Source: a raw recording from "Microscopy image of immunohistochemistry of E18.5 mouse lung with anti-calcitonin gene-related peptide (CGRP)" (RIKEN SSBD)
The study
The authors examine how pulmonary neuroendocrine cells, found singly or in clusters called neuroepithelial bodies, come to be arranged in developing mouse airways. Embryonic lung lobes are cultured at an air-liquid interface and imaged as two-photon z-stacks.

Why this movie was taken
To follow labelled cells over time in living lung, genotype Shh-Cre/+; R26R-H2B-mCherry; Ret-EGFP/+. By the general method this is an E13.5 cranial lobe (stage not recorded for this file). Green: Ret-EGFP, in neuroendocrine cells of the airway epithelium and also in mesenchymal neuronal cells, so green alone does not identify a cell. Magenta: H2B-mCherry in epithelial nuclei; bright specks may be debris or autofluorescence. Channel identities are inferred. Left: maximum projection of 16 planes 7 µm apart, where cells at different depths can appear to touch. Right: plane 6 alone; cells can enter or leave it. Each panel is a 132 x 132 µm crop. 33 frames, 39 min apart by file metadata (archive lists 30 min), 0 to 20 h 48 min. No treatment is recorded. No drift or bleach correction; time in culture before imaging and proximal-distal orientation are unknown.

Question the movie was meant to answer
Do the green cells change position, shape, number or contact with one another over time, and if so, how, relative to the epithelium?

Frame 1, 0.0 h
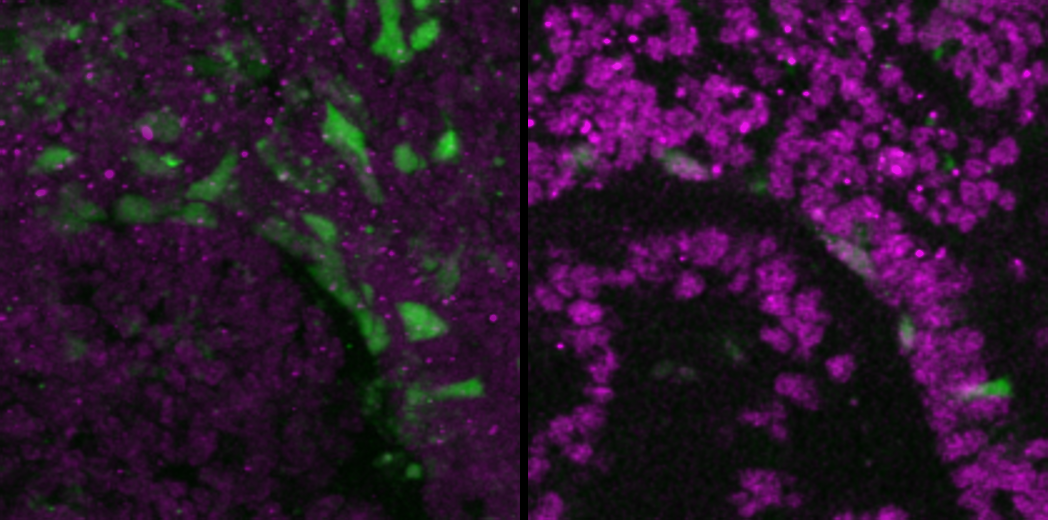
The developing airway is a tube of epithelial cells, all descended from Shh-expressing endoderm and so carrying H2B-mCherry in their nuclei, surrounded by mesenchyme that this Cre leaves unlabelled. Within the epithelium, some progenitors become neuroendocrine cells, which sense airway conditions and signal to nerves and neighbouring cells. In other work, Notch signalling limits how many cells take this fate. They end up solitary or in neuroepithelial bodies, often at branch points. A cluster could form by local division, by recruitment of neighbours into the fate, or by cells moving together; following Ret-EGFP cells live can help separate these.

At the start, Ret-EGFP cells are already numerous and varied: some rounded, others wedge-shaped or drawn out. Several line up along the epithelial border beside a nucleus-poor gap, which could be lumen or unlabelled mesenchyme. In the single plane, two elongated cells at this border overlap H2B-mCherry, supporting epithelial, probably neuroendocrine, identity, and lie parallel to the edge. Farther along, a rod-shaped cell instead spans part of the epithelium's thickness. Bright cells seen only in the projection could be neuronal. Apparent chains there may be cells stacked at different depths, so contact is unproven, and one frame cannot show movement.

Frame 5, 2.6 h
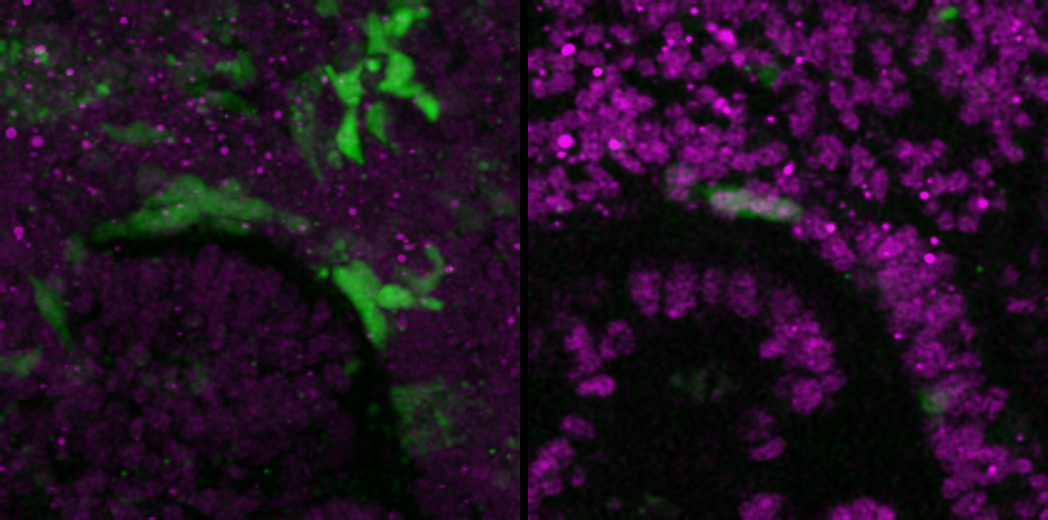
The Ret-EGFP epithelial cells are rearranging within hours, and their neighbour relationships look fluid. Along the bend in the epithelium, three elongated cells lie end to end in the same plane at 1.3 h, joined by thin extensions, and are still strung together at 2.0 h as the outermost stretches along the flank. By 2.6 h two nuclei share one compact unit about 25 µm long, a dim rounded cell lies beside it, and the flank position is empty in this plane. The unit could be the first two cells after the third left the plane, or the last two after the third slid back; this interval is too long to decide. H2B-mCherry overlap supports an epithelial, probably neuroendocrine, identity.

The wider border population resolves into a crown group and a flank group, which a dimmer curved cell, separate at 2.0 h, overlaps by 2.6 h. The cell spanning the epithelium changes too: its EGFP-rich body lies away from the border at 0.7 h, spans the full thickness at 1.3 h and is brightest at the border by 2.0 h before dimming, so it probably shifted basally. Such changes suggest active crawling, resembling the "slithering" described in other work, though tissue flow and uncorrected drift may contribute. No division is evident. A separate bright group becomes branched, but its identity remains uncertain.

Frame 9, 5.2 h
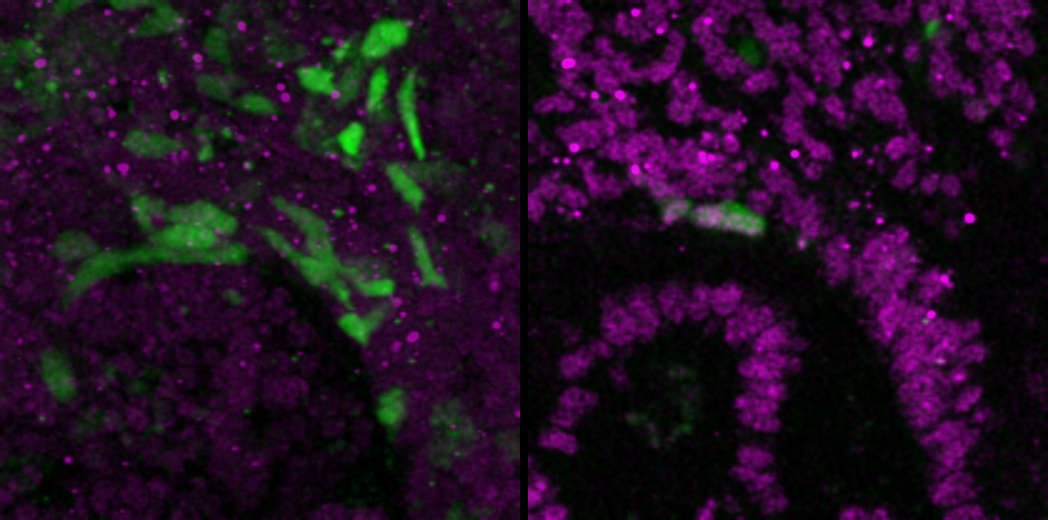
The Ret-EGFP cells keep exchanging neighbours, so early contacts do not hold. In the single plane, the compact pair at the border opens by 3.2 h: a rounded cell stands apart from its elongated partner, then leaves the plane by 4.5 h. At 5.2 h a longer unit holding two nuclei is back, with a third smaller cell against its end, though whether the same partner returned is unknown. The elongated cell's EGFP-rich cytoplasm extends past its nucleus toward one end at 3.2 h and toward the other at 4.5 h, suggesting a migrating cell that switches its leading side. The rounded cell shows no mitotic chromatin, so division is unlikely.

Flank cells spread into separate spindles, and the bright branched group loosens into individual cells, still of uncertain identity. Farther down the flank, a bright wedge appears on the border at 3.2 h where the epithelium-spanning cell had been, with a thin process still pointing across the epithelium. It is probably that cell, now settled basally as a bright flank cell. The tissue drifts, but changing gaps between neighbours imply additional cell motion. The neighbouring nuclear ring resembles another airway; if so, the gap is mesenchyme and these cells hug the basal surface.

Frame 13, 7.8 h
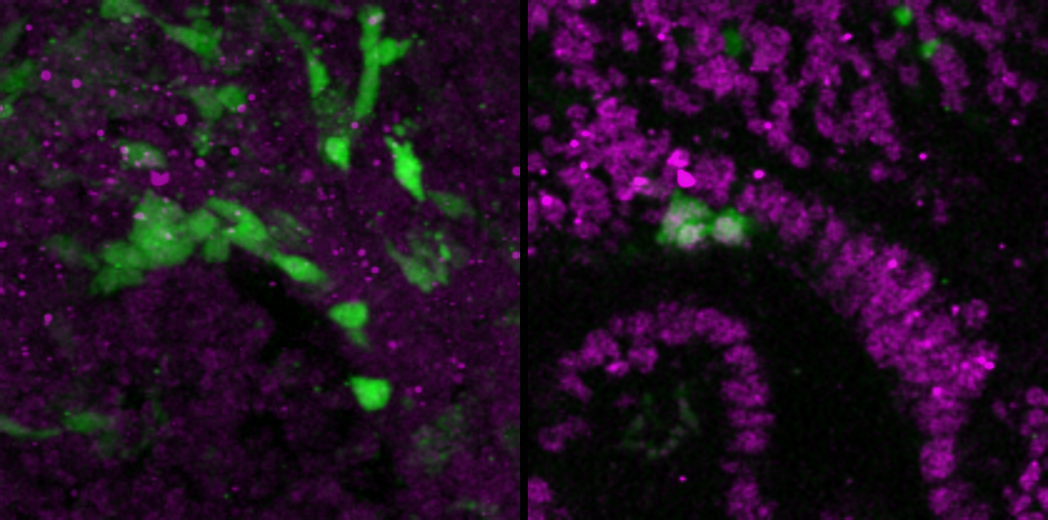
The Ret-EGFP cells at the bend are changing from a flat row into a compact group. In the single plane, three nuclei marked by H2B-mCherry sit in drawn-out EGFP-positive cells at 5.9 h, joined by thin extensions; the surrounding nuclei show that this section was taken at a different depth, so the extra stretching there may not be real. Two nuclei remain clear at 6.5 h in a row about 27 µm long and 10 µm deep. By 7.2 h the cells have thickened, with two nuclei stacked beside a third, and at 7.8 h the group is about 25 µm long and 15 µm deep, so this is more than a momentary touch.

No mitotic figure is visible, and three cells were already in plane, so gathering explains this better than division, though a mitosis could fall between frames and cells may arrive from other depths. Gaining height along the epithelium suggests cells trading their hold on the basal matrix for contact with one another, as in an early neuroepithelial body; adhesion itself is not imaged.

Nearest flank spindles now meet the crown in projection, while two farther cells shorten into separate wedges, so gathering is local.

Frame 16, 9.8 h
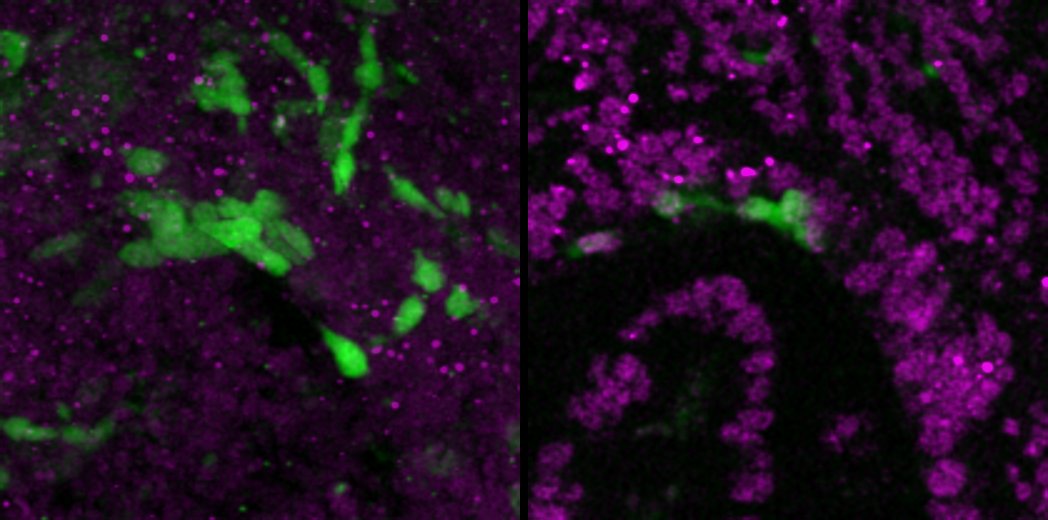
The neuroendocrine group is gaining members. In the single plane, a further H2B-mCherry nucleus with EGFP-positive cytoplasm, at least the fourth, appears at the flank-facing end by 8.5 h and extends along the border by 9.1 h. No mitotic figure is visible, so it more likely arrived from another depth than was born here, although a quick division could be missed. At 9.8 h the in-plane group looks open, a tight cluster joined to another cell by a thin strand. The surrounding epithelial nuclei change pattern sharply in the same frame, so the section has moved in depth and a true loosening is not shown. In projection the crown stays bunched throughout and the nearest flank spindle is absorbed into it, so the group as a whole is not dispersing.

At 9.1 h that spindle sends a long thin process down the border while the bright flank cell points a shorter tapered tip back at it, leaving only a narrow gap. The spindle's process has gone by 9.8 h, whereas the flank cell is teardrop-shaped with its tail still pointing at the crown. Both cells were probably probing toward each other; any advance of the flank cell's body is hard to separate from tissue drift. Its former neighbour dims and can no longer be followed reliably.

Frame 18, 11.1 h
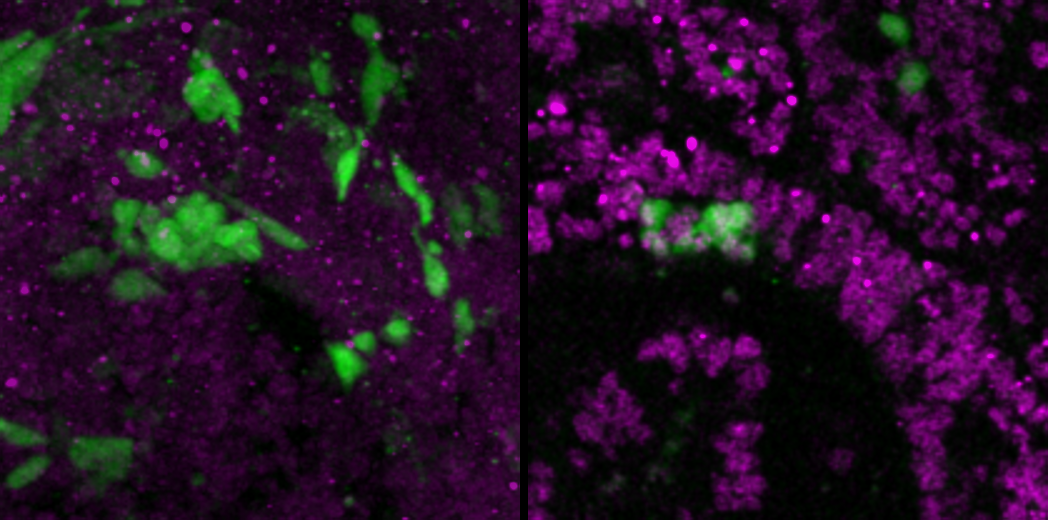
The neuroendocrine cells at the bend are drawing together into a compact, layered cluster that looks much more like a neuroepithelial body. In the single plane, the thin strand gives way by 10.4 h to a continuous file of EGFP-positive cells with H2B-mCherry nuclei; by 11.1 h this has shortened from about 40 to 30 µm along the border and become about two nuclei deep. More nuclei are now in plane, partly because the section is still shifting in depth, but the projection also shows overlapping, stretched cells becoming rounded and tightly packed. Cells probably shorten their protrusions and pile against one another as adhesion wins over crawling. No clear mitotic figure is visible, though a division could be missed. A nucleus with little EGFP sits among them, possibly a trapped non-neuroendocrine neighbour.

A spindle remains alongside the cluster. The bright flank cell stretches toward the cluster at 10.4 h, then retracts into a wedge by 11.1 h without clear body advance, so the extension may have been exploratory; two small rounded cells now sit beside it.

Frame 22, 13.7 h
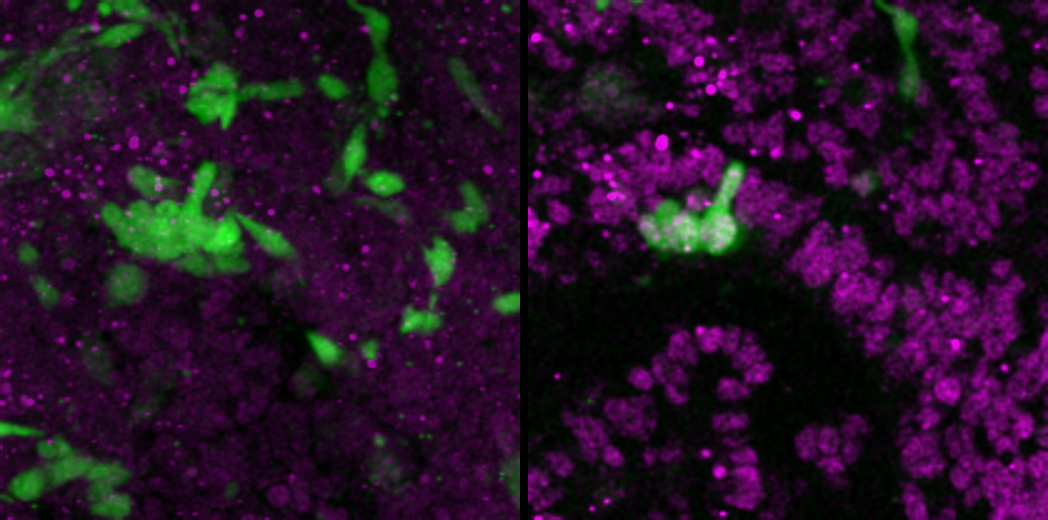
The neuroepithelial-body-like cluster is holding together while one of its cells rises across the epithelium. At 11.7 h an elongated cell at the flank-facing end already tilts away from the border beside a low-EGFP nucleus; by 12.3 h the Ret-EGFP cells form a tight row without it. The rising cell lifts the cluster's height there from about 15 µm to 21 µm at 12.3 h and 25 µm at 13.0 h, becoming a club on a narrow neck, then a straight rod at 13.7 h ending near the epithelium's far edge. H2B-mCherry fills both club and rod, so a nucleus has probably moved out with the cell body; this is more than a thin process. It could be a cell restoring an apical position or squeezing in or out, and luminal contact is not shown. A low-EGFP nucleus lies in the crook of the rod at 13.7 h, so the trapped neighbour may have been pushed to the cluster's far side.

The adjacent spindle shortens and points into the cluster without clearly merging. The bright flank cell stretches toward the cluster at 12.3 h, then shortens. In projection, a solitary rounded cell beyond the cluster's far side also extends a process toward it at 12.3 h and withdraws it by 13.0 h. Other cells meet in pairs farther away, so contact-seeking continues outside the cluster.

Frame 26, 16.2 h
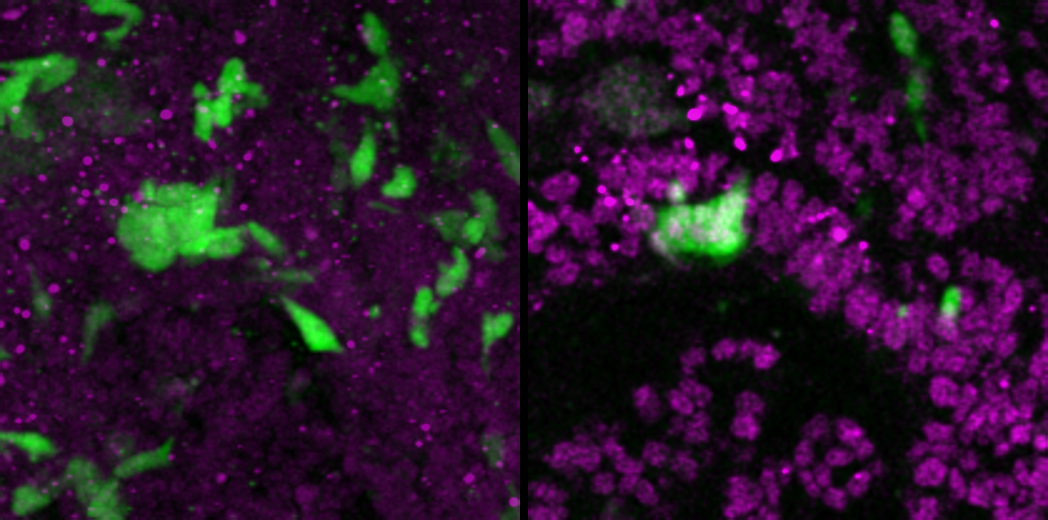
The neuroendocrine cluster is consolidating into a compact, taller block and probably recruits a free cell. In projection, the solitary cell beyond its far side lengthens at 14.3 h, caps the cluster by 15.0 h and flattens against it at 15.6-16.2 h; this happens at another depth, so true contact is unproven, but it is the clearest case of a separate cell arriving without division. In the single plane, the rod becomes a broad-based wedge by 14.3 h with H2B-mCherry in its base and little in its thin tip. The nucleus has probably settled back into the cluster, leaving a true process that still reaches about 25 µm above the base at 15.0 h. A second cell rises beside it at 15.0 h; the low-EGFP nucleus in the notch between them is gone from view by 15.6 h, and the notch itself has filled by 16.2 h. A tapered tip remains, fitting the columnar, lumen-directed form of a neuroepithelial body, though luminal contact is unproven.

In projection, ragged edges round up, probably as cells maximise mutual contact. No clear mitosis explains the thickening. The bright flank cell lengthens and closes on the cluster by about 6 µm, its rear end following, so its body is moving. Another H2B-mCherry-positive cell appears farther along the epithelium and stays solitary in this plane.

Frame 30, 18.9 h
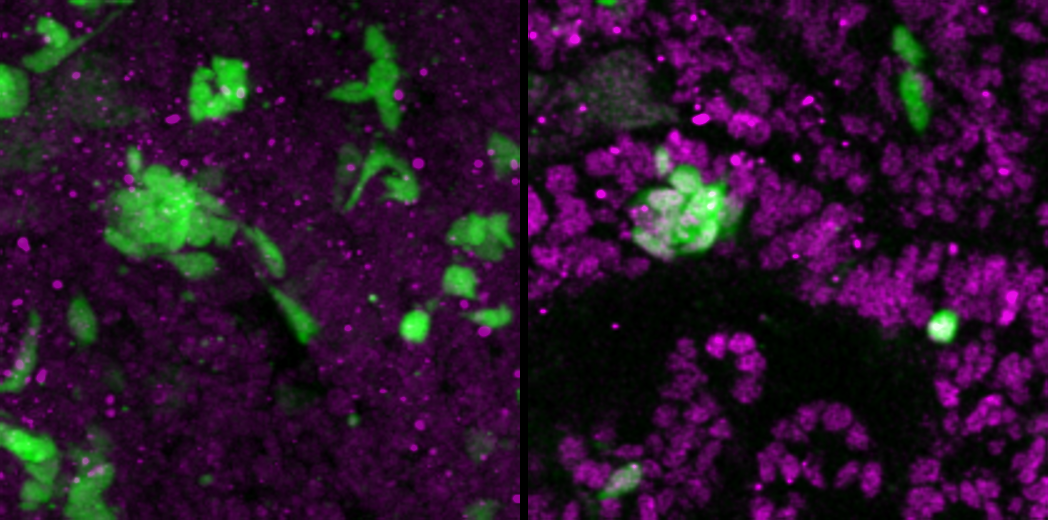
The neuroendocrine cluster keeps its members but is still remodelling inside, settling from a block into a rounded, rosette-like body. In the single plane its cells send separate fingers across the epithelium at 16.9 h. The flank-facing tip draws down from about 22 to 15 µm above the base at 18.2 h and is partly back at 18.9 h, so it is dynamic rather than lost. On the opposite shoulder a small H2B-mCherry-containing knob stays at the far side throughout. By 18.9 h several H2B-mCherry nuclei, each outlined by EGFP-rich cytoplasm, pack together. Tighter mutual adhesion probably drives the rounding, though some nuclei may have entered from other depths; stable luminal access remains unshown.

At the cluster's margin, a thin cell lies along the border at 17.6-18.2 h, suggesting that edge cells still slide. The bright flank cell and nearby spindle form a near-continuous trail to the cluster, their tips meeting in projection at 18.2 h, but the cells stay distinct. The solitary epithelial cell stays elongated until 18.2 h, then rounds abruptly at the basal margin as neighbouring nuclei clear from around it; this could precede division, or reflect detachment or stress. Elsewhere, a branched group closes into a ring and two cells form an arch, so contacts also form outside the cluster, among cells of uncertain identity.

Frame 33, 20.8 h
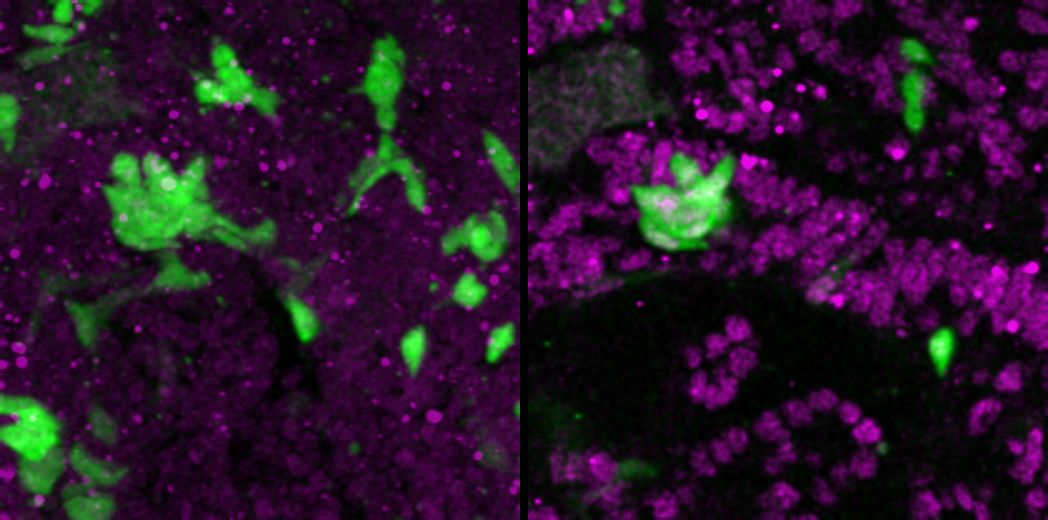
The neuroendocrine cluster holds together as its cells repeatedly reach across the epithelium from a shared base. The rosette bunches up at 19.5 h but already carries two fingers, one at its flank-facing corner; by 20.8 h several rise about 25 µm above a smooth base at the border, with low-EGFP nuclei between them. Fingers from several members suggest a collective search for the lumen, though luminal contact remains unshown.

The nearest spindle stretches to the cluster and appears joined in projection at 19.5 h, shortens at 20.2 h, and is joined again by two strands at 20.8 h. The bright flank cell shortens its tip and stays behind, breaking their trail. Below the cluster, dim cells grow thin, branching processes that nearly link, and in the single plane one faint strand runs along the basal border toward the cluster's base. These could be mesenchymal neuronal cells, but their identity is unproven.

The solitary cell shifts about 7 µm from the edge of the epithelium into the nucleus-poor gap and becomes teardrop-shaped without dividing. It is clearly H2B-mCherry-positive at 19.5 h but not at 20.2-20.8 h, perhaps because its nucleus left the section; it may be crawling over the basal surface or leaving the epithelium. A weakly EGFP-positive epithelial cell also becomes clearer, probably entering the plane, though switching on Ret is possible. Elsewhere the ring opens, while the arch touches its branched neighbour in projection, so contacts outside the cluster remain reversible.

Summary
Neuroendocrine cells arise among airway epithelial progenitors and can become neuroepithelial bodies if they collect together. Here Ret-EGFP cells begin as a loose population along the epithelial edge beside a nucleus-poor gap, probably mesenchyme (0 h). Until about 7 h they stretch along this surface, touch and part, and one cell spanning the epithelium probably shifts to its basal side (0.7-3.2 h). Cells at the bend thicken into a group at 7.2-7.8 h, gain at least a fourth in-plane nucleus at 8.5 h and pack into a layered cluster by 11.1 h; the looser views at 5.9 h and 9.8 h come from sections at other depths. The cluster then persists. From about 12 h members extend across the epithelium, forming a taller block (16.2 h), a rounded body (18.9 h) and several processes above a shared base (20.8 h). A free cell probably joins it at 14.3-16.2 h. Crawling probably gives way to mutual adhesion, although neither adhesion nor force is imaged. Outside the cluster, contacts keep forming and breaking.

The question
Partly answered. The labelled cells clearly change shape and contacts: the single plane shows separate cells at 0 h, an elongated unit at 5.2 h, a cluster at 11.1 h and a compact body at 16.2-20.8 h, overlapping H2B-mCherry and staying at the epithelial edge. The in-plane group grows from about 10 µm deep at 6.5 h to 25 µm at 20.8 h while staying 25-30 µm long, apart from a brief spread to nearly 40 µm around 9-10 h. Position changes too: the bright flank cell closes on the cluster by roughly 15 µm between 8.5 and 16.9 h, then stalls, and a free cell comes to cap the cluster in projection. Tissue drift and cells crossing planes still prevent reliable paths. More labelled cells gather in plane, but total number is unresolved. Gathering of existing cells explains this best; no clear division was seen, but 39-minute intervals could miss one, and new Ret expression remains possible. Luminal contact is unproven.

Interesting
First, cluster members reach far across the epithelium only after gathering. The first carries H2B-mCherry out with it at 13.0-13.7 h and then leaves a nucleus-free tip, so cell bodies as well as processes move. A tip at the flank-facing corner dips at 18.2 h but returns. They may be searching for the lumen; the movements are clear, their purpose uncertain. Apical-junction and membrane reporters with faster volume imaging would test it.

Second, EGFP in the bend cells roughly doubles, both in the plane and in projection, while Ret-EGFP cells elsewhere brighten less and H2B-mCherry hardly changes. Contact or maturation could raise Ret expression, but thickness, packing and EGFP accumulation could also explain it. I am fairly sure of the brightening, unsure of its cause; per-cell EGFP/mCherry ratios and Ret RNA imaging would help.

Third, at 20.8 h dim cells with thin processes lie beneath the cluster's base, and one strand follows the basal border in the single plane, possibly early innervation. Confidence is low; neuronal staining and a neural-lineage reporter would identify them. The solitary cell that slips into the nucleus-poor gap after 18.9 h looks continuous with the earlier H2B-mCherry-positive cell, so a Ret-EGFP epithelial cell may be crawling basally or leaving the epithelium; a membrane reporter would show which.

